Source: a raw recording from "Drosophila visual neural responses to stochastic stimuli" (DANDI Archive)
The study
The authors use two-photon microscopy to image neurons of the motion-detection circuit in the optic lobe of living fruit flies viewing visual stimuli. T4 (light edges) and T5 (dark edges) are direction-selective; T4 receives excitation from Mi1 and Tm3 and inhibition from Mi4 and the amacrine cell CT1. Ion channel expression was altered in single cell types to ask how input timing sets speed tuning.

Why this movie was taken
It is one recording of many, from a female with Mi4 synapses blocked by tetanus toxin (T4T5_GC6f_Mi4_TNT); other flies carry channel manipulations or are controls. T4 and T5 express GCaMP6f, brighter when calcium rises. Left: fluorescence, fixed contrast. Right: dF/F against each pixel's 25th percentile in the clip, -61.2% (black) to +552.2% (white), dim pixels damped. The clip covers 0 to 59.69 s, raw frames 1-780 of 12762, four averaged per frame, at the stated 13 Hz (the series header says 3 Hz, taken as an error). It was smoothed by 1 px and enlarged 2x. Stored frames appear motion-corrected; black margins or jumps may remain. Stripes or uniform flicker are probably stray stimulus light. Stimulus timing and scale are not recorded; the view may be rotated or mirrored. The clip was not chosen for its content and may be uneventful.

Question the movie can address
Does T4/T5 calcium fluorescence change during this minute in a fly with Mi4 output blocked, and if so, where and when?

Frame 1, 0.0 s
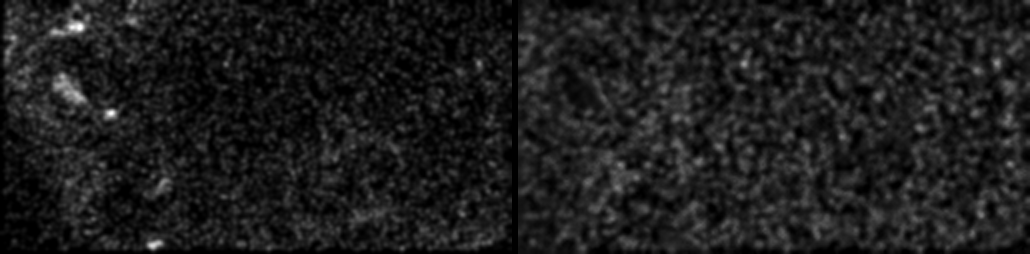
T4 and T5 neurons compute the direction of moving light and dark edges, respectively. T4 dendrites lie in the innermost medulla layer and T5 dendrites in the first lobula layer; both send axons to the lobula plate, where four layers each carry one preferred direction. Each T4 dendrite compares neighbouring points in space: Mi1 and Tm3 excite its centre, while GABAergic Mi4, C3 and CT1 contact the side where preferred motion leaves [PMC6338461, PMC7069908]. Here tetanus toxin cleaves synaptobrevin in Mi4, stopping its vesicle release, so T4 should lose one delayed inhibitory input while CT1 and C3 remain. T5 gets its base inhibition from CT1 and should be less affected. The test is whether and when calcium rises in these cells.

At the start, the population appears quiet. GCaMP6f is clear in only a few compact structures at one side of the field, near a faint curved outline; these are probably neurites or terminals with high resting signal, but their cell type and layer cannot be assigned. The brightest elongated patch is about 20% below its own baseline in dF/F, more likely because it is slightly out of focus than because its calcium is low. Elsewhere, including the close-up, scattered specks look like photon noise in dim tissue, so weak activity there could go undetected.

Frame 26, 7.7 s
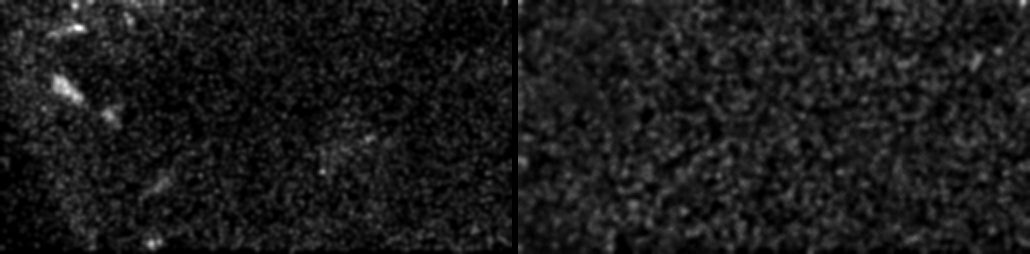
The labelled T4/T5 population shows one brief, weak response as the recording begins and is then quiet to 7.7 s. At 0.3-0.6 s the faint band along the curved tissue margin brightens along its length at once, and it is back at rest by 0.9 s. The rise exceeds the slight field-wide lift of stray light in that first second. A sudden change on the screen could drive many retinotopic cells together in this way, though tissue settling as imaging starts could contribute. Afterwards no calcium rise holds its place in dF/F. A faint patch of processes in mid-field is slightly clearer from 1.2 s onward without a matching dF/F signal, so focus or alignment is as likely as activity.

Silencing Mi4 therefore does not visibly set off ongoing firing here. That is plausible: removing inhibition does not itself drive a cell, and T4 still needs excitation from Mi1 and Tm3, while CT1 and, from other work, glutamatergic Mi9 can still restrain it. Stray screen light stays low and level from about 1.5 s, so these cells are probably quiet because nothing is moving in front of the fly.

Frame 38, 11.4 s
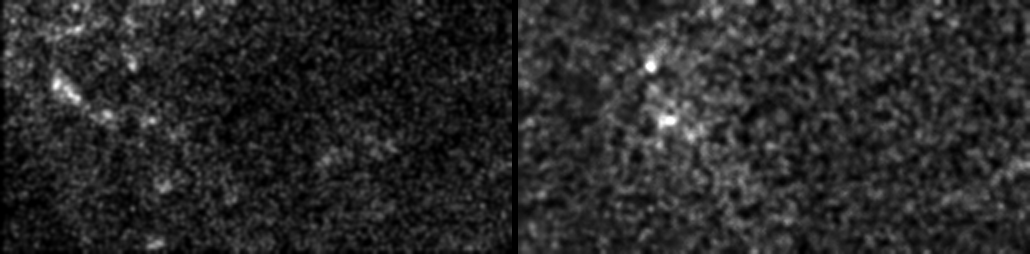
A small group of T4/T5 processes shows the first strong calcium rise of the clip. One focus beside the persistently bright neurites begins to rise at 11.1 s, and by 11.4 s two compact foci and a weaker neighbour are active in both raw fluorescence and dF/F. An onset within about 0.6 s suits GCaMP6f reporting voltage-gated calcium entry in depolarised neurites, and the patchiness suits retinotopic cells, each driven from a small part of the visual field. Near-white dF/F partly reflects their dim baseline.

A visual stimulus is the likely cause. Stray light has been climbing across the whole field since about 8.6 s, by the same amount in bright tissue, dim tissue and beyond the tissue, so the screen is probably brightening. It also lifts dF/F everywhere, so only signals that stand out locally count as calcium. Five other flies of this series, one of them a control without manipulation, also respond within about 11-14 s of the start of their recordings. Tissue movement is less likely: the brightest neurite dims by only about 15%, within its usual fluctuation, and stays in place. If the screen is brightening, light-edge T4 cells are the likelier responders.

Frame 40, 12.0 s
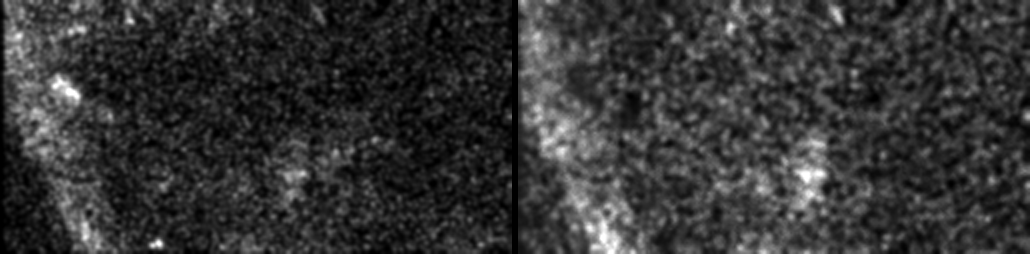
T4/T5 processes now appear to respond in sequence across the tissue, which favours calcium signalling over the focus shift considered earlier. The two foci of 11.4 s have largely faded by 11.7 s, as diffuse activity appears farther from the bright neurites; by 12.0 s a compact patch is active farther still, in mid-field. Meanwhile, a band along the curved tissue margin brightens first at one end, then farther along, in both raw fluorescence and dF/F.

Neighbouring retinotopic cells activated in turn by a moving edge would produce such progressions, with GCaMP6f fading quickly behind them. The two paths may be separate T4/T5 arbors mapping the same visual space, though their layers remain unknown. The bright neurite and a small spot near the margin stay in place, so lateral drift is unlikely, but the neurite's dimmer extension fades, so some axial movement may contribute.

If this is visual drive, T4/T5 cells remain excitable with Mi4 output blocked; their direction tuning cannot be judged.

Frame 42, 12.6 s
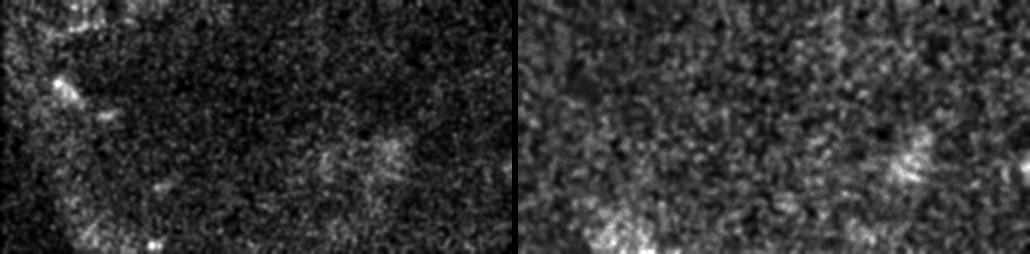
The T4/T5 wave keeps travelling in the direction it had already taken, with new processes activating as earlier ones return toward baseline. The mid-field patch active at 12.0 s has weakened and broken up by 12.3 s, and by 12.6 s a different patch, farther from the bright neurites, is active in both raw fluorescence and dF/F. Along the tissue margin, the band quietens behind the wave, while its leading end peaks at 12.3 s and is already fading at 12.6 s.

Successive retinotopic neighbours, each briefly depolarised by a passing edge, would explain this, with calcium clearance and GCaMP6f kinetics setting the fall within about 0.3-0.6 s. The dimmed process beside the bright neurite reappears, so part of its earlier loss was probably a brief focus shift, but that cannot easily produce an ordered advance at two sites.

Responses thus remain local and brief without Mi4 output, perhaps because CT1 and other inhibition persist; without a control, altered timing cannot be excluded.

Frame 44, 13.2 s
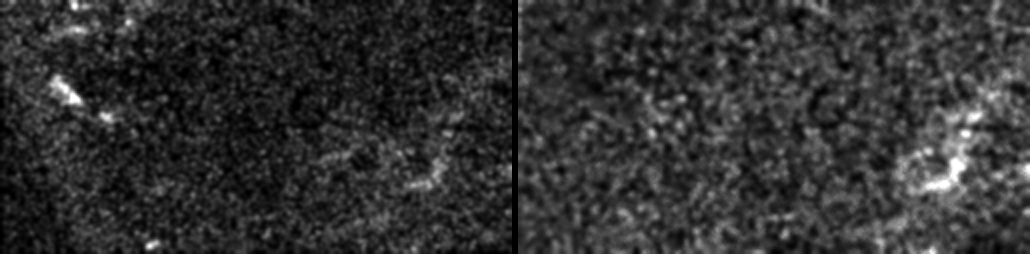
The T4/T5 activity moves another step along the same path, and its front is now a narrow, continuous line of processes rather than a diffuse patch. The patch active at 12.6 s stays active at 12.9 s, with two bright foci on its leading side. By 13.2 s its interior has dimmed, while an angled, beaded strand just beyond it is bright in both raw fluorescence and dF/F. A row of neighbouring retinotopic processes depolarised together by an extended edge would give such a front, but a single branching neurite filling with calcium could look similar.

The band along the tissue margin has faded to near background, so that response was transient too.

The persistently bright neurite and its neighbour also sharpen by 13.2 s, so a slight focus change may add to the strand's crispness. It would not readily explain the continued ordered advance. Signals still rise and fall locally with Mi4 output blocked, but whether the decay is slowed needs a control.

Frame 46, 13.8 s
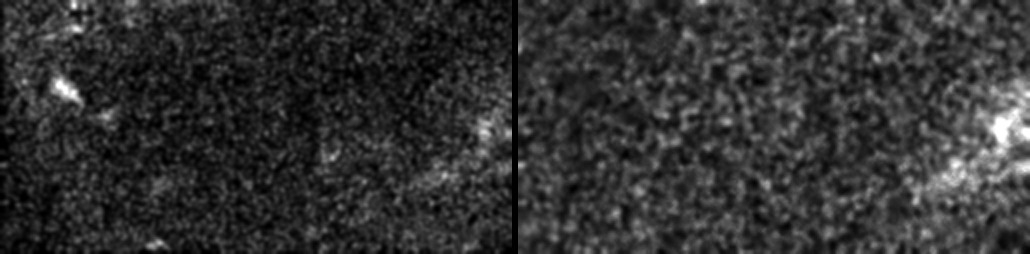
The T4/T5 wave advances to the border of the imaged area, while the processes behind it lose calcium signal where they stand. The lower part of the strand seen at 13.2 s is still active at 13.5 s in nearly the same place, as weaker activity spreads beyond its upper part. By 13.8 s that lower part is only a diffuse glow, and a compact focus farther along dominates both raw fluorescence and dF/F. This suits different retinotopic cells being recruited in turn better than a single neurite filling, the alternative raised at 13.2 s.

The narrow front broadened within 0.3 s, so its crispness was probably partly a matter of focus; the neighbour of the bright neurite also dims then, while that neurite stays put.

The lingering glow could be calcium clearance and GCaMP6f decay, or continuing input. Without a control it cannot be attributed to lost Mi4 inhibition, and any further travel lies outside the view.

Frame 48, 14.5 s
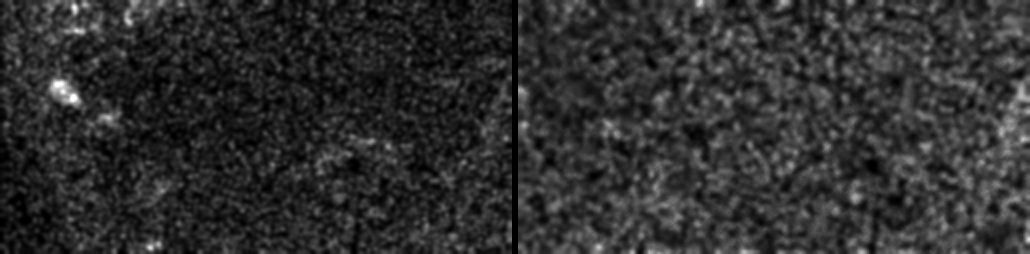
The T4/T5 processes in view return close to rest as the wave leaves the imaged area, so the whole passage lasted roughly 3 s. The compact focus that dominated at 13.8 s is much weaker by 14.2 s, and by 14.5 s only a faint dF/F glow remains at the border. The trailing strand fades into the background first and the border last, the order expected if cells lose their drive in the sequence they gained it.

Once excitation ends, calcium extrusion and GCaMP6f unbinding probably set this fall of about 0.6 s. The persistently bright neurites stay bright, so a general loss of signal is unlikely. Faint mid-field processes show in fluorescence without a dF/F rise, so they are probably resting structures.

With Mi4 output blocked, these processes show no sustained calcium after the wave. That argues against runaway excitation here, but a modestly prolonged response could be missed without a control.

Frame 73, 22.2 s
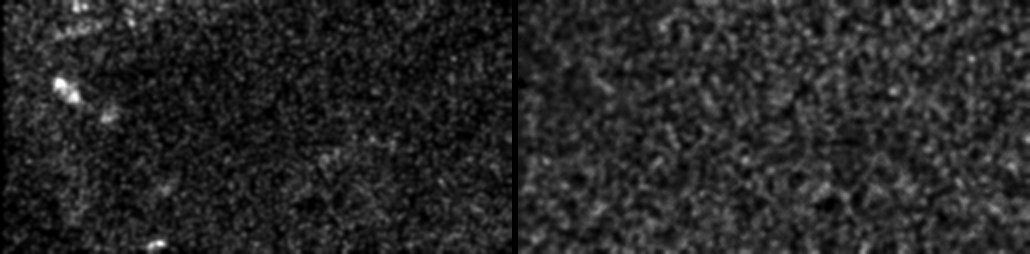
The T4/T5 population returns to rest after the wave and stays there, with no second sequence of responses up to 22.2 s. The last glow at the border is gone by about 15 s, and no later dF/F signal holds its place or advances. The response therefore ended within roughly a second or so of the wave reaching the border, with no rebound or repeated discharge visible here.

A thin curved process in mid-field is clearest at 15.7 s, then fades and changes outline between frames. Its brightest part has no matching dF/F rise, so it is more likely a resting neurite moving in and out of focus than an active one. The bright neurites persist throughout.

Lost Mi4 output thus leaves no obvious self-sustaining activity in these processes. Stray light stays high with only a slow decline from about 13 to 21 s, so the screen probably stays bright with nothing moving on it. The cells respond to the passing change and not to steady light, as expected of motion detectors. The evenly raised dF/F background in this period is that light, not calcium. The light begins to fall from about 21 s, still without a response.

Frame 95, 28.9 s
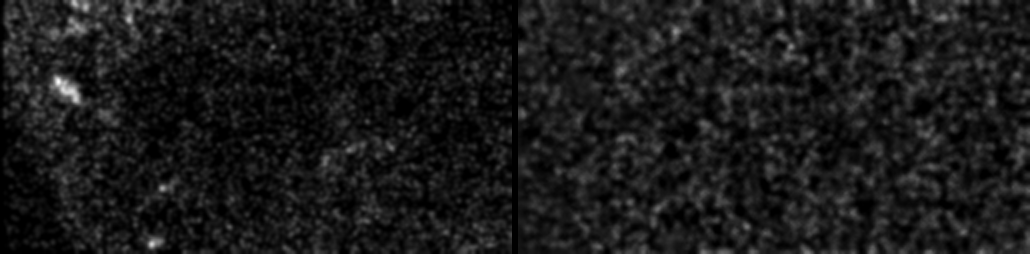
The T4/T5 population responds a second time and again outward, from tissue near the bright neurites to the border. A patch beside those neurites, close to where the first wave began, is active at 23.7 s with diffuse processes beyond it. Activity then steps through mid-field from 24.0 to 24.9 s and reaches a band of processes near the border at 25.2-25.8 s, bright in both raw fluorescence and dF/F. By 26.5 s it is gone, and the cells stay quiet to 28.9 s. A faint oblique strand near the border at 22.5-23.1 s comes earlier and lies off this path.

The border band uses largely the same processes as the first wave, so the same retinotopic cells or cells of one preferred direction were probably driven again. Two things differ. Stray screen light is now falling, from about 21 to 27 s, and the band along the curved margin, strong in the first wave, stays silent. A dark edge following a light edge in the same direction would explain both: in other work T4 answers light edges and T5 dark ones [PMC7069908]. The margin band may then be T4 dendrites, while the outward path holds both types, as lobula plate axons would.

Other flies of the series, including a control, respond at about 23-25 s too, so spontaneous firing is unlikely. With Mi4 output blocked, these processes recover and respond again.

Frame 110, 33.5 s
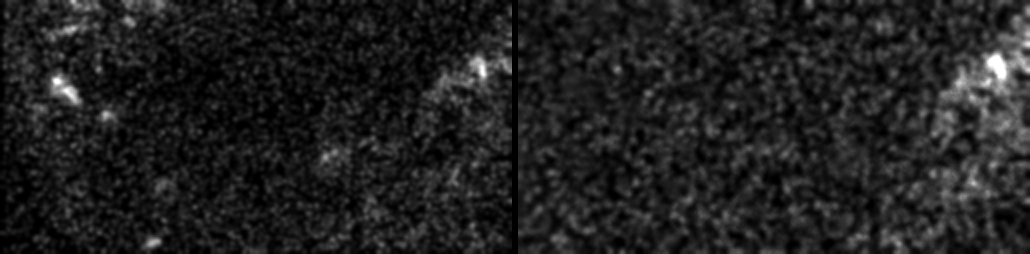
T4/T5 processes near the border respond for a third time, after more than six seconds of quiet. No dF/F signal holds its place from 29.5 to 32.9 s. A focus and a thin oblique strand appear at the border at 33.2 s, and by 33.5 s one intense focus and a weaker oblique band are active in both raw fluorescence and dF/F, with a diffuse rise nearby. The bright neurites stay in place, so tissue movement is an unlikely cause, and the fast rise fits strong depolarisation opening calcium channels.

Unlike the earlier waves, this response has no mid-field lead-in, so an edge is probably entering from the opposite direction. Stray screen light was low and level from about 27 s and begins to rise at 32.9-33.2 s, so the screen is probably brightening again, as in the first wave. There the light climbed for about 2.5 s before calcium rose; here the two start almost together, as expected if the edge now starts on the side viewed by the border cells. Several other flies of the series also respond at about 33-35 s, so the drive is almost certainly visual. The cells still respond repeatedly with Mi4 output blocked, but one passage cannot show direction tuning.

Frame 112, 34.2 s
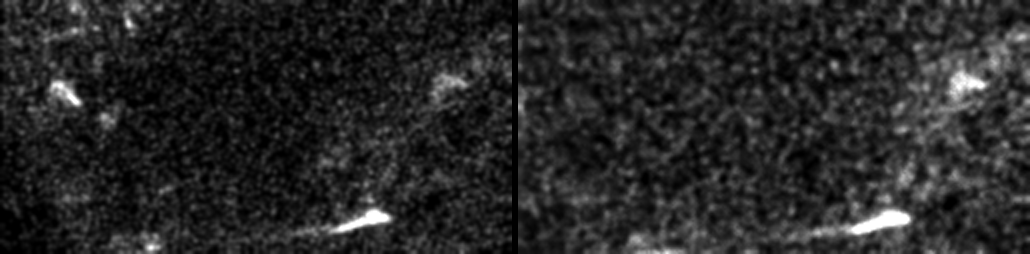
The T4/T5 response now spreads inward from the border, opposite to the earlier waves, which supports the reversed edge suggested at 33.5 s. The border focus gives way at 33.8 s to a row of active foci reaching toward mid-field; by 34.2 s only a compact patch on the inner side of the original focus remains strong. Meanwhile, a separate thin process between the border and the curved margin appears at 33.8 s and becomes intense by 34.2 s in both raw fluorescence and dF/F, with a fainter tail pointing toward the margin. Strong calcium entry into a neurite or bundle would explain this rise; a focus shift is less likely because the bright neurites stay in place.

The border processes active now lie beside those of the outward waves, with little overlap. This favours separate T4/T5 subtypes, each preferring one direction, over single cells answering both ways. In the lobula plate such subtypes end in adjacent layers, which would give neighbouring parallel bands like these. Screen light is still rising, so T4 answering a light edge is the likelier source. Direction preference thus seems at least partly preserved with Mi4 blocked, though how sharply it is tuned cannot be measured here.

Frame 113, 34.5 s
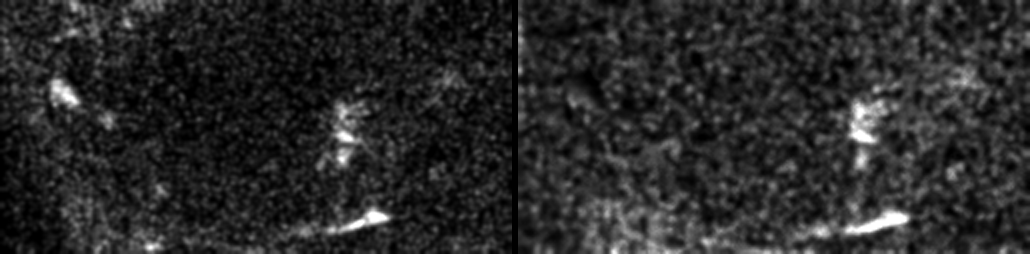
The T4/T5 response continues inward: the patch near the border loses most of its signal within about 0.3 s, while a new group of processes fires in mid-field. These form a short row of separate foci, bright in both raw fluorescence and dF/F, lying across the direction of travel as expected of retinotopic neighbours reached together by an edge. The jump leaves little activity between the two sites, so intervening cells may be out of the focal plane, unlabelled or undriven.

The thin process between the border and the curved margin remains intense but slightly narrower, and its weaker tail now reaches farther toward that margin, in the same inward direction. This may be recruitment of adjoining neurites or calcium spreading within one. The nearest end of the margin band, the end reached last in the first wave, is also starting to respond.

A small paired dark-and-light edge in dF/F at the bright neurite suggests slight tissue movement, too little to create the mid-field foci. The reversed sequence is thus better supported, and the rising screen light again points to a light edge; its link to Mi4 block remains untested.

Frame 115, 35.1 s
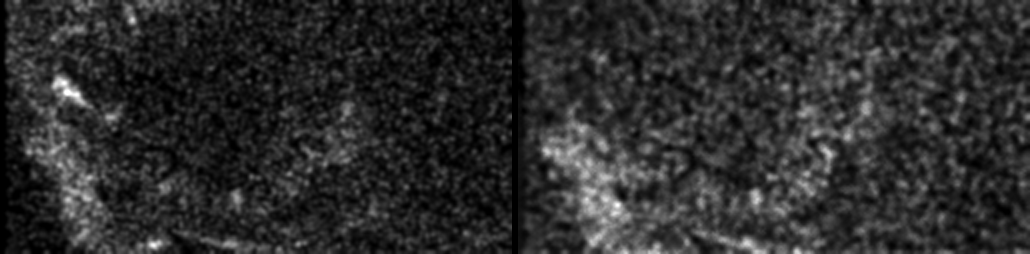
The T4/T5 response keeps moving away from the border and now recruits the band along the curved tissue margin, the same structure that responded in the first wave. Its end below the bright neurites begins to rise at 34.5 s and is intense at 34.8 s; by 35.1 s that end is fading as the middle of the band, closer to the neurites, takes over. This is the reverse of its order in the first wave. The mid-field foci persist at 34.8 s, then give way to a weaker, broken arc shifted farther inward. The thin process between border and margin fades within 0.3 s as another stretch farther inward lights up, then dims.

Near-simultaneous activity in several places probably reflects separate T4/T5 arbors mapping the same visual region, or one wide edge. The margin band answers motion in both directions through largely the same tissue, as expected of T4 dendrites, whose four subtypes intermingle in one medulla layer. It responded when the screen was brightening both times and was silent when it dimmed, which also fits T4.

The bright neurite changes outline by 35.1 s, so slight tissue movement may contribute to the diffuse look, but not readily to ordered shifts. The link to Mi4 block stays untested.

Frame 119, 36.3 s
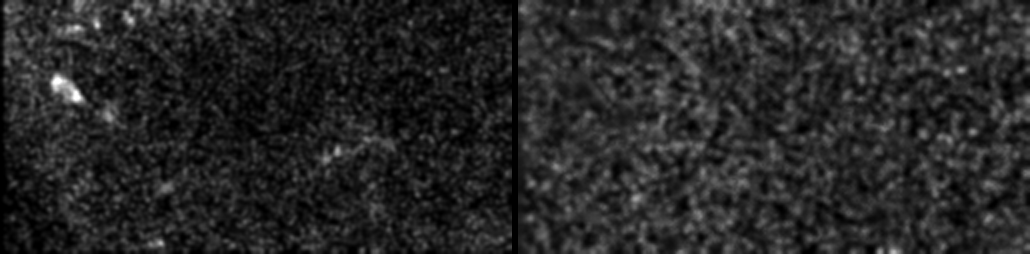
The third T4/T5 response sweeps past the bright neurites and ends, with the last processes recruited at the far side of the view. Activity in the margin band moves on along it: the middle peaks at 35.4 s and the far end, where the first wave entered the band, at 35.7 s, and by 36.3 s little remains. A separate group beyond the neurites is active at 35.7 s, its focus shifting in the same direction at 36.0 s before fading by 36.3 s. The mid-field arc and the thin process had already faded, leaving one small mid-field focus until about 35.7 s.

This order suits retinotopic cells losing drive as an edge moves on, with calcium clearance and GCaMP6f decay behind it. The passage lasted about 3 s, close to the first wave but reversed, and the margin band took about 1 s each time, consistent with similar edge speeds. Stray screen light levels off as the response ends, as it did then, so the light edge has probably finished crossing.

The bright neurites persist, and the thin curved mid-field process has no dF/F rise, so it is probably at rest. Mi4 block again leaves no obvious sustained calcium.

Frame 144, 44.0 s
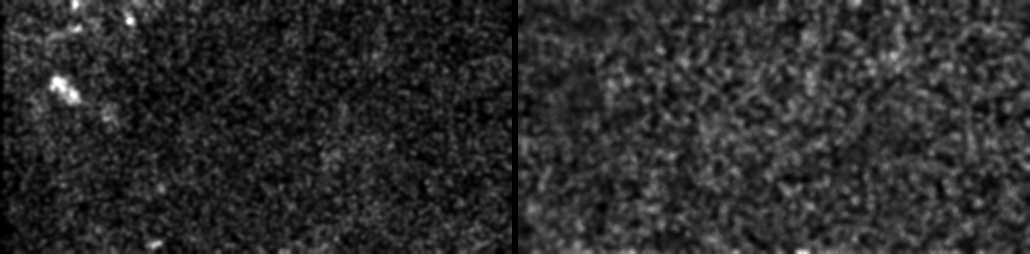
The T4/T5 population stays at rest for almost 8 s after the third response, with no calcium rise in dF/F that holds its place or advances. Isolated bright points at 37.5 and 41.5 s each appear only once and have no neurite shape, so they are more likely detector noise than firing cells.

The thin mid-field process fades and blurs, still without a dF/F rise, while the bright neurites persist, which fits slight focus change around a resting neurite.

As after the first wave, the cells show no rebound or delayed discharge with Mi4 output blocked. Stray screen light stays high and almost level from about 38 s, as it did after the first wave, so the screen is probably bright and still and the cells simply lack excitatory drive. CT1 or other inhibition may help, though this quiet cannot separate those causes. The earlier responses all came while the light was rising or falling, so their spacing reflects when an edge crossed the cells' receptive fields and gives no reason to suspect spontaneous firing.

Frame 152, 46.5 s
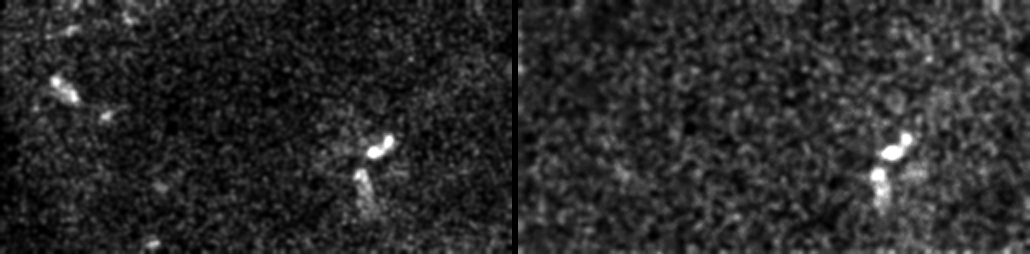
T4/T5 processes respond for a fourth time, again from the border inward, as in the third response. The cells are quiet through 45.2 s. Border processes become active by 45.5 s, and a looser, branching strand farther in follows by 46.2 s. By 46.5 s the border activity is nearly gone, while several intense mid-field foci stand out in both raw fluorescence and dF/F. The upper foci lie on or near the thin process called resting earlier, so that process may belong to cells now filling with calcium. Steady bright neurites make tissue movement an unlikely cause.

Stray screen light begins to fall at about 46.3 s, so this is probably a dark edge following the light edge of the third wave in the same direction, just as the second followed the first. T5 cells, which lack strong direct Mi4 input, are then the likelier responders. Several other flies of the series, including a control, also respond at about 45-47 s. Mid-field activity at about 12, 24.5, 34.5 and 46.5 s therefore reflects a light and a dark edge moving outward, then a light and a dark edge moving inward. Both directions evoke calcium with Mi4 output blocked, in largely different processes.

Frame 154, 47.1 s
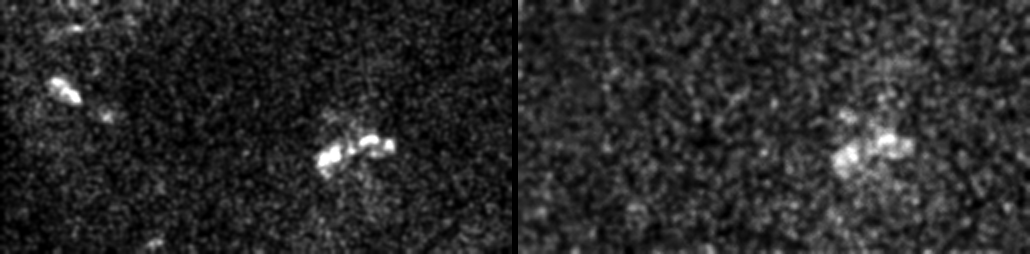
The fourth T4/T5 response peaks in mid-field and extends inward before starting to subside. At 46.8 s the foci active at 46.5 s join a curved row of processes, and a new cluster lights up at its inner end, toward the bright neurites. By 47.1 s the lower focus has faded almost completely, while the row holds its place and outline at lower dF/F. Signal that dims in place suits calcium clearance and GCaMP6f decay after drive has passed, whereas the new inner cluster suits recruitment of further retinotopic cells.

A thin strand links the lower focus to the row at 46.8 s, so some foci may be branches of one neuron rather than separate cells. The row stays clear in raw fluorescence partly because it follows the curved process visible at rest, which supports that process belonging to active cells.

Unlike the third response, no rise is evident along the margin band, below the bright neurites or in the thin process near it. The band was silent in the second wave too, and in both cases screen light was falling. A dark edge that drives T5 but not T4 would explain this, if the band is T4 dendrites in the medulla. Mi4 block need not be invoked.

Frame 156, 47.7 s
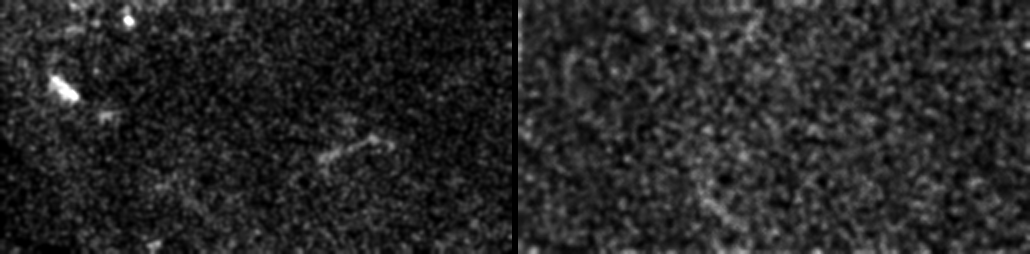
The mid-field T4/T5 processes finish their fourth response and return to rest where they stand. The curved row loses most of its dF/F signal by 47.4 s, its inner end fading last, and by 47.7 s none is distinguishable from noise. A fall of about 0.6 s matches the end of the first wave, and suits calcium clearance and GCaMP6f decay once excitation stops. What remains in raw fluorescence is a thin curved neurite along the same path, which strengthens the view that this resting process belongs to the cells that had just fired.

The wave may be moving on: at 47.7 s a faint oblique strand appears farther inward, weakly in both raw fluorescence and dF/F. Its neurite-like shape favours newly recruited cells over noise, but one moment is not enough to be sure. A spot beyond the bright neurites brightens with little dF/F rise, so refocusing is at least as likely as firing. Mi4 block again leaves no lingering calcium in the row.

